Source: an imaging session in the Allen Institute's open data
# Less than a millimetre decides which motor cortex cells fire while a mouse drinks

In this session a mouse earned the same water reward 74 times, and its motor cortex answered in two quite different ways. Usually one pair of neurons lit up during drinking. On about a fifth of rewards that pair stayed silent and another pair took over. The difference was an accident of the apparatus: on those trials the water spout had stopped 0.7 to 0.8 mm closer to the mouth.

The experiment was built to study something else, how a mouse learns to control a single neuron. That neuron doubled its bursting, but its baseline glow also dimmed, and the mouse earned no more. The cells around it tell the clearer story. Several follow where the spout is, how the mouse is drinking, and whether it has recently had water.

## The circuit and the experiment

Excitatory neurons in layer 2/3 of primary motor cortex combine signals about touch and body position with input from other cortical areas and the thalamus. They drive the deeper neurons that send commands to the brainstem and spinal cord. Here 25 of them, chosen by the experimenter, were imaged 125 µm below the surface in a head-fixed male mouse nearly seven months old. They carried the calcium indicator GCaMP6s. Activity is given as the rise in fluorescence, in percent of each cell's baseline, after removing the background glow that the cells share.

One cell, the conditioned neuron, was wired to a motorised spout. A sound opened each trial. Whenever the neuron's fluorescence passed a threshold, the spout moved toward the mouth in steps of about 0.7 mm, roughly a tenth of a second later. Nine steps within ten seconds, followed by a lick, released water. The spout then stayed where it was until the next trial, which could begin only once the neuron had gone quiet. The mouse completed 74 of 101 trials in 23.5 minutes, after a rest recording of 5.6 minutes. It always licked within about 0.2 s of the spout's arrival, so it evidently knew the apparatus.

Unusually, every trial was followed by blue light, lasting 2.3 s at the median, during which the cells could not be imaged. It was presumably optogenetic stimulation, but the records do not name its target. All the task results come from a mouse receiving it.

In other work with this task, mice raised the conditioned neuron's activity within tens of trials and succeeded more often, while most neighbouring cells changed little (Daie and colleagues, bioRxiv 2026, PMC12991118).

## 1. Two pairs of cells divide drinking by spout distance

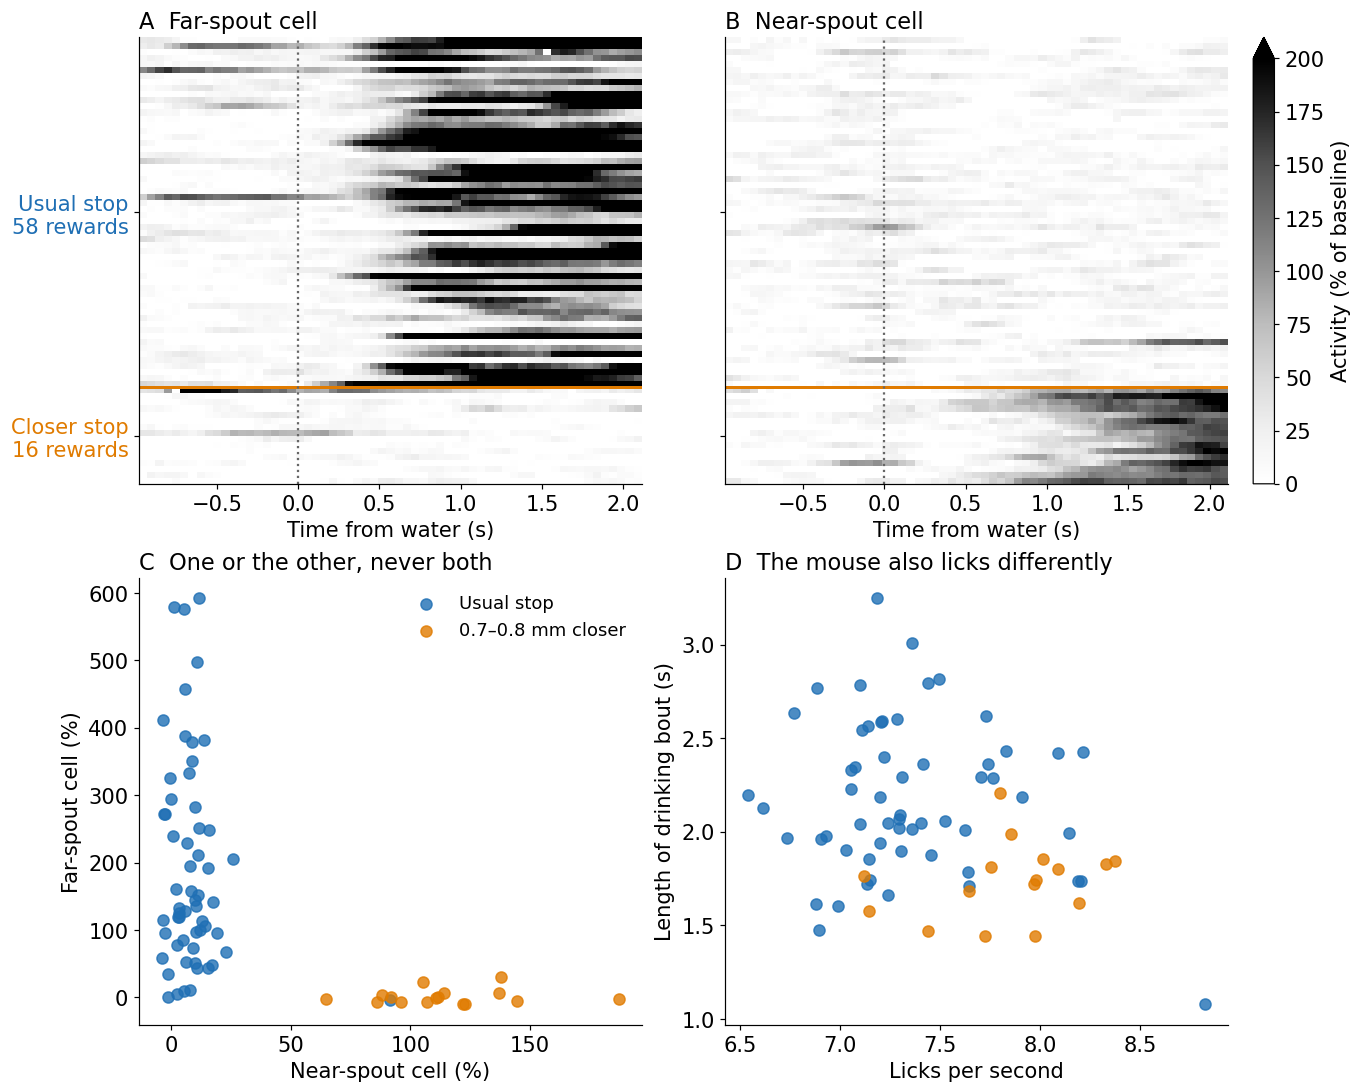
On 58 rewarded trials the spout halted after its ninth step. On the other 16, the conditioned neuron was still driving it on arrival, and extra step commands sent it on toward the end of its travel.

One neuron, the far-spout cell, averaged 191% in the second second of drinking at the usual stop and 1% at the closer one (panel A, where each row is one reward). It was active, meaning above 50%, on 49 of the 58 usual stops and on none of the closer stops. A near-spout cell did the reverse (B). It was active on all 16 closer stops and on just one usual stop, averaging 114% against 9%. The two were never active on the same reward (C), where chance would give about 11 coincidences. Each had a companion. One fell from 74% to 4% when the spout came closer, and the other rose from 2% to 98%.

Overshoots came from large bursts in the conditioned neuron, so the burst itself might have thrown the switch. The trials argue against this. On 22 rewards a large burst left the spout at the usual stop, and the near-spout cell fired on only one. On 13 rewards a similarly large burst carried the spout further, and it fired on all 13. Slow drift cannot explain the switch either, because the two kinds of trial were interleaved. The brain did shift by about a micrometre during drinking, but similar shifts at other times left both cells nearly at baseline.

The mouse also drank differently (D). At the closer stop it licked 7.9 times a second instead of 7.3, and finished in 1.75 s instead of 2.1 s. Those differences overlap, whereas the cells' switch was almost absolute. Yet the one usual stop that recruited the near-spout cell had the fastest and shortest licking of all, hinting that the manner of drinking matters. That cell also outlasted the licking. Six seconds after the water, with the spout still parked close, it stood at 65%, against 4% after a usual stop.

Mice are known to re-aim the tongue quickly when a spout moves (J Physiol 2025, PMC11870073). The likeliest reading here is that the two distances call for different postures, or make the spout touch the face differently, and that these cells belong to one posture or contact each. Inhibition between the pairs could sharpen the divide, but that is a guess. In either case, a cell that looks like a reward cell can fall silent for the same reward delivered less than a millimetre away.

## 2. An approach cell often fires when the spout is almost in reach

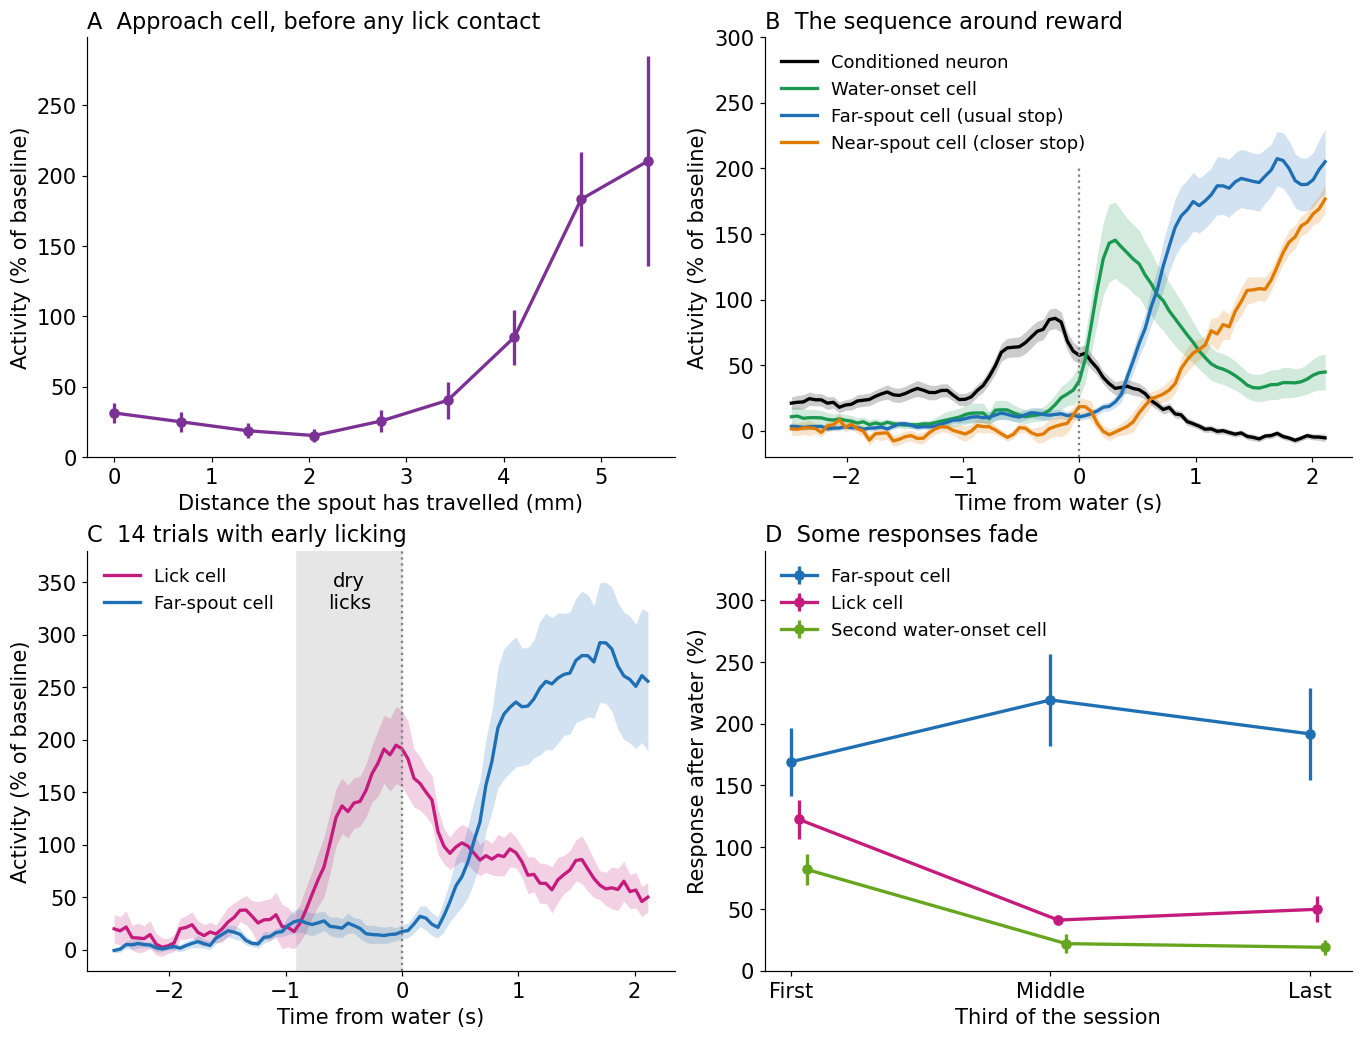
Spout position mattered before drinking too. One neuron averaged 22% while the spout covered its first five steps, then 145% once it was within about 2 mm of the usual stop, before any lick had touched it (panel A). That average comes from large, intermittent bursts: the cell was active on about a third of approaches, and on nearly half of those in which the spout lingered. This approach cell was not counting time. Its activity with the spout near was much the same early, midway and late in a trial, at 148%, 129% and 156%. About five other cells showed far weaker versions of the preference.

When a trial timed out with the spout stranded just short, the approach cell sometimes fired on into the pause. It averaged 134% after 16 such near misses, mostly owing to six of them, against 3% after 11 misses that left the spout far away and 2% after rewards.

In the published version of the task, a pole on the spout lets the whiskers sense its approach. The cell could be receiving that touch, or taking part in a reach toward the water. Its intermittency, and the small shifts of the brain that went with its activity, favour a movement made on only some trials.

## 3. Cells respond in turn at reward, and the conditioned neuron falls quiet

Nine of the 25 cells rose by more than 10 percentage points in the two seconds after water, and five fell by as much from their levels during the approach. The responses came in order (panel B). The conditioned neuron peaked 0.2 s before the water, as the task requires. A water-onset cell reached half its peak 0.1 s after the water and was already declining by half a second. The far-spout cell followed at 0.7 s or, at the closer stop, the near-spout pair at about 1.3 s. The slow indicator stretches these delays, but the later cells also started later, by 0.4 to 0.8 s. Water and the spout's last step came almost together, so either could be the trigger.

On 14 trials the tongue reached the spout well before water was available, while it was still one step short (C). The far-spout cell's companion rose from 5% to 163% during these dry licks. This lick cell therefore needs no water, but it barely responded to licking at the closer stop, so it probably follows how far the tongue must stretch. The far-spout cell stayed at 18% and rose at its usual delay after the water. It may need the water itself, or the spout at just the usual distance.

The conditioned neuron fell quiet during drinking. It produced no burst in a total of 104 s of established drinking, where its average rate predicts 15. This was more than recovery from the burst that had just earned the water. A second burst followed within about one to two seconds after 22 of 70 unrewarded bursts, but after only 1 of 42 rewarded ones. Probably the input that drives this cell is withdrawn when the mouse turns to drinking, or the drinking cells recruit local inhibition.

## 4. Some drinking responses fade within minutes

With the spout at the usual stop, the lick cell's response during drinking fell from 122% in the first third of the session to 41% and 50% in the next two (panel D). A second water-onset cell fell from 82% to 22% and 19%. Most of the loss had happened by about the thirtieth trial, seven minutes in.

The mouse kept making 14 to 15 licks in the first two seconds of each reward, and the far-spout cell held up, at 169%, 219% and 192%. The focal plane drifted by less than a micrometre. The lick cell's baseline did fall by a fifth, but in the middle third it still reached about 200% on dry licks. Neither a general dimming nor a loss of interest in the water fits these results.

The fading might reflect the vigour or salience of the first rewards to a thirsty animal. Given the lick cell's sensitivity to distance, a subtle change of posture could also produce it.

## 5. The conditioned neuron doubles its bursts without earning more

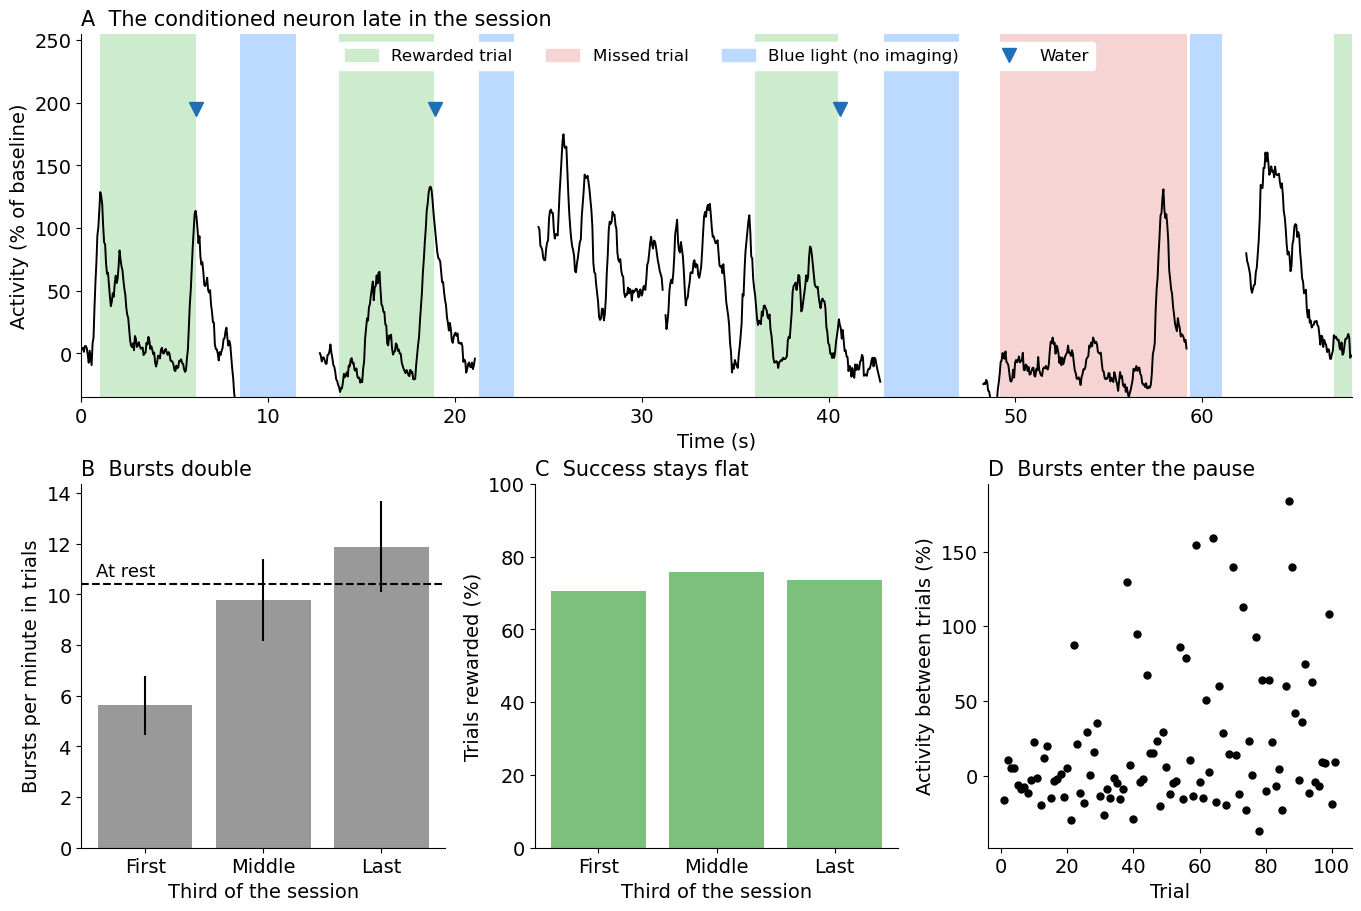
The conditioned neuron fired in brief bursts, counted here when they rose more than about 55% above baseline (panel A). During trials it made 5.6 bursts a minute in the first third of the session, 9.8 in the second and 11.9 in the last (B; p = 0.003 against shuffled trial order). Yet success stayed at 71%, 76% and 74% (C), and the mouse collected just over three rewards a minute throughout. The median trial shortened from 7.9 to 6.0 s, but trials varied too much for that trend to be reliable.

The apparatus probably hid part of the gain. The spout followed raw brightness, and this neuron's baseline dimmed by about 8% while the typical cell's held steady. Replayed without the dimming, about four of the last third's nine misses become successes. The feedback was also noisy: about half of the spout's steps came when the neuron's half-second average was below threshold, and even missed trials advanced a median of six steps. Bursts still mattered, occurring in 68 of 74 successes against 13 of 27 misses. All six successes without a burst came in the first third, most while the experimenter had temporarily lowered the threshold.

Two observations weigh against calling the rise a learned skill. First, the neuron already made about 10 bursts a minute in the last four minutes of rest, though it may have been picked for being busy then. Fed through the task's rule, that activity would have won 98% of trials, or 67 to 82% after allowing for its brighter baseline at rest. The mouse actually won 73%.

Second, the extra bursts were not tied to the opening sound, which evoked no reliable response in this cell. They spread into the pause between trials (D), where the neuron was active after 1 of 34 trials in the first third and 11 of 34 in the last. Activity there postponed the next trial, and the average delay grew from 0.3 to 1.3 s. However, pauses also lengthened in the published study, where mice did learn.

The rise could be reinforcement of a general state in which this cell fires, or the waning of a suppression brought on by starting the task. This session cannot separate the two. Longer blue light was followed by no detectable change in the neuron's activity, and the neuron burst freely between light pulses just before the task. A slower effect of the light on learning remains possible, because no trial went without it.

## 6. The last outcome lingers into the next trial

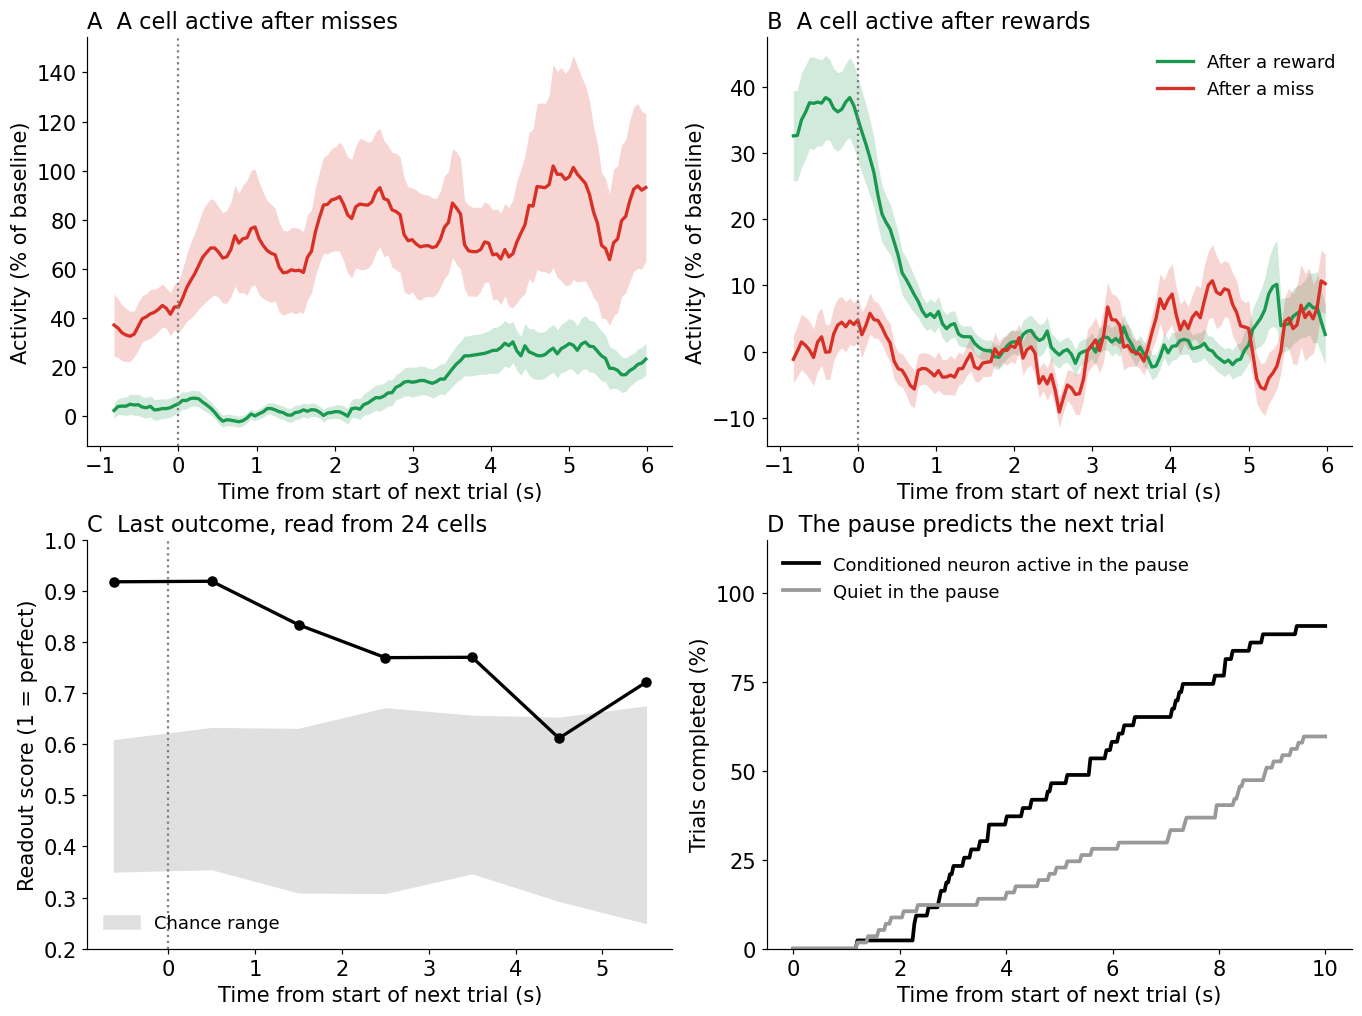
A new trial began a median of seven seconds after water, yet the circuit had not returned to a common starting point. In the last second of the pause, three cells were more active after a miss and six after a reward. In the first two seconds of the new trial, 10 of the 25 differed.

The clearest, a miss cell, averaged 66% in those two seconds after a miss and 2% after a reward (panel A). It was switched on after 17 of 26 misses and 4 of 74 rewards. Following a reward it crept back as the trial wore on, reaching 49% after six to eight seconds, so it may reflect time spent without water more than failure as such. The second water-onset cell showed the opposite preference, 35% against 1% late in the pause, and shut off within about a second of the new trial (B).

Together, the 24 unconditioned cells revealed the previous outcome with a score of 0.92 on held-out trials, where 0.5 is chance and 1 is perfect (C). The score was still 0.77 three to four seconds into the new trial, and near chance a second later. Leftover indicator signal cannot account for this, since bursts in these cells decayed by half within about a second. The parked spout explains only a part: the score remained 0.83 without the four cells most sensitive to its position, and the difference outlasted the spout's withdrawal.

The state of the circuit in the pause also predicted performance (D). When the conditioned neuron had been active enough to delay a trial, that trial succeeded 39 times out of 43, against 34 of 57 otherwise. The neuron went on bursting more often well into those trials, 12.6 against 7.4 times a minute. Such pauses were commoner after misses, and the mouse did somewhat better after a miss than after a reward, 88% against 68%. That weaker effect (p = 0.04) was no longer reliable once the neuron's activity in the pause was taken into account.

Motor cortex neurons are known to distinguish successful from failed grasps in rats (Cereb Cortex 2025, PMC12448896), but uninstructed movements also shape activity widely across the mouse brain (Nat Neurosci 2025, PMC12779545). What lingers here need not be a stored memory. A mouse that keeps trying after a miss, and settles after a drink, would produce the same pattern.

## 7. Rest says little about which cells the task will use

Counting bursts that stood clear of its own noise, the typical cell was about as active during the task as at rest, with 2.9 against 3.2 a minute. But activity moved to different cells. Their ranking from busiest to quietest was consistent between the two halves of rest (correlation 0.77) and the two halves of the task (0.85), and weakly related between rest and task (0.13, or up to about 0.4 by other measures of activity).

Cells that more than doubled their rate included four that have already appeared: the lick cell, from 0.6 to 7.3 bursts a minute, and the miss, approach and near-spout cells. Seven others dropped below half their resting rate. The conditioned neuron and one other cell were the busiest in both conditions.

Many cells' activity thus seems to depend on whether their particular action or sensation occurs. Shared inhibition could keep the typical rate steady while the active cells change, although no inhibitory cells were recorded.

## What this session suggests

These results come from 25 hand-picked cells in one mouse, and several rest on one or two neurons. The spout's overshoots were not randomly assigned, and no video was available to show what the paws, jaw and whiskers did.

Within those limits, upper motor cortex appears to divide a simple act finely. Different cells are active when the spout is nearly in reach, when the tongue stretches for it, when water arrives, and when the mouse drinks at one distance or another. That has a consequence for interfaces of this kind. A burst in one neuron moved the spout slightly further, and a different pair of its neighbours then fired for seconds. What looks like a direct influence between nearby cells can travel out through the machine and back through the body.

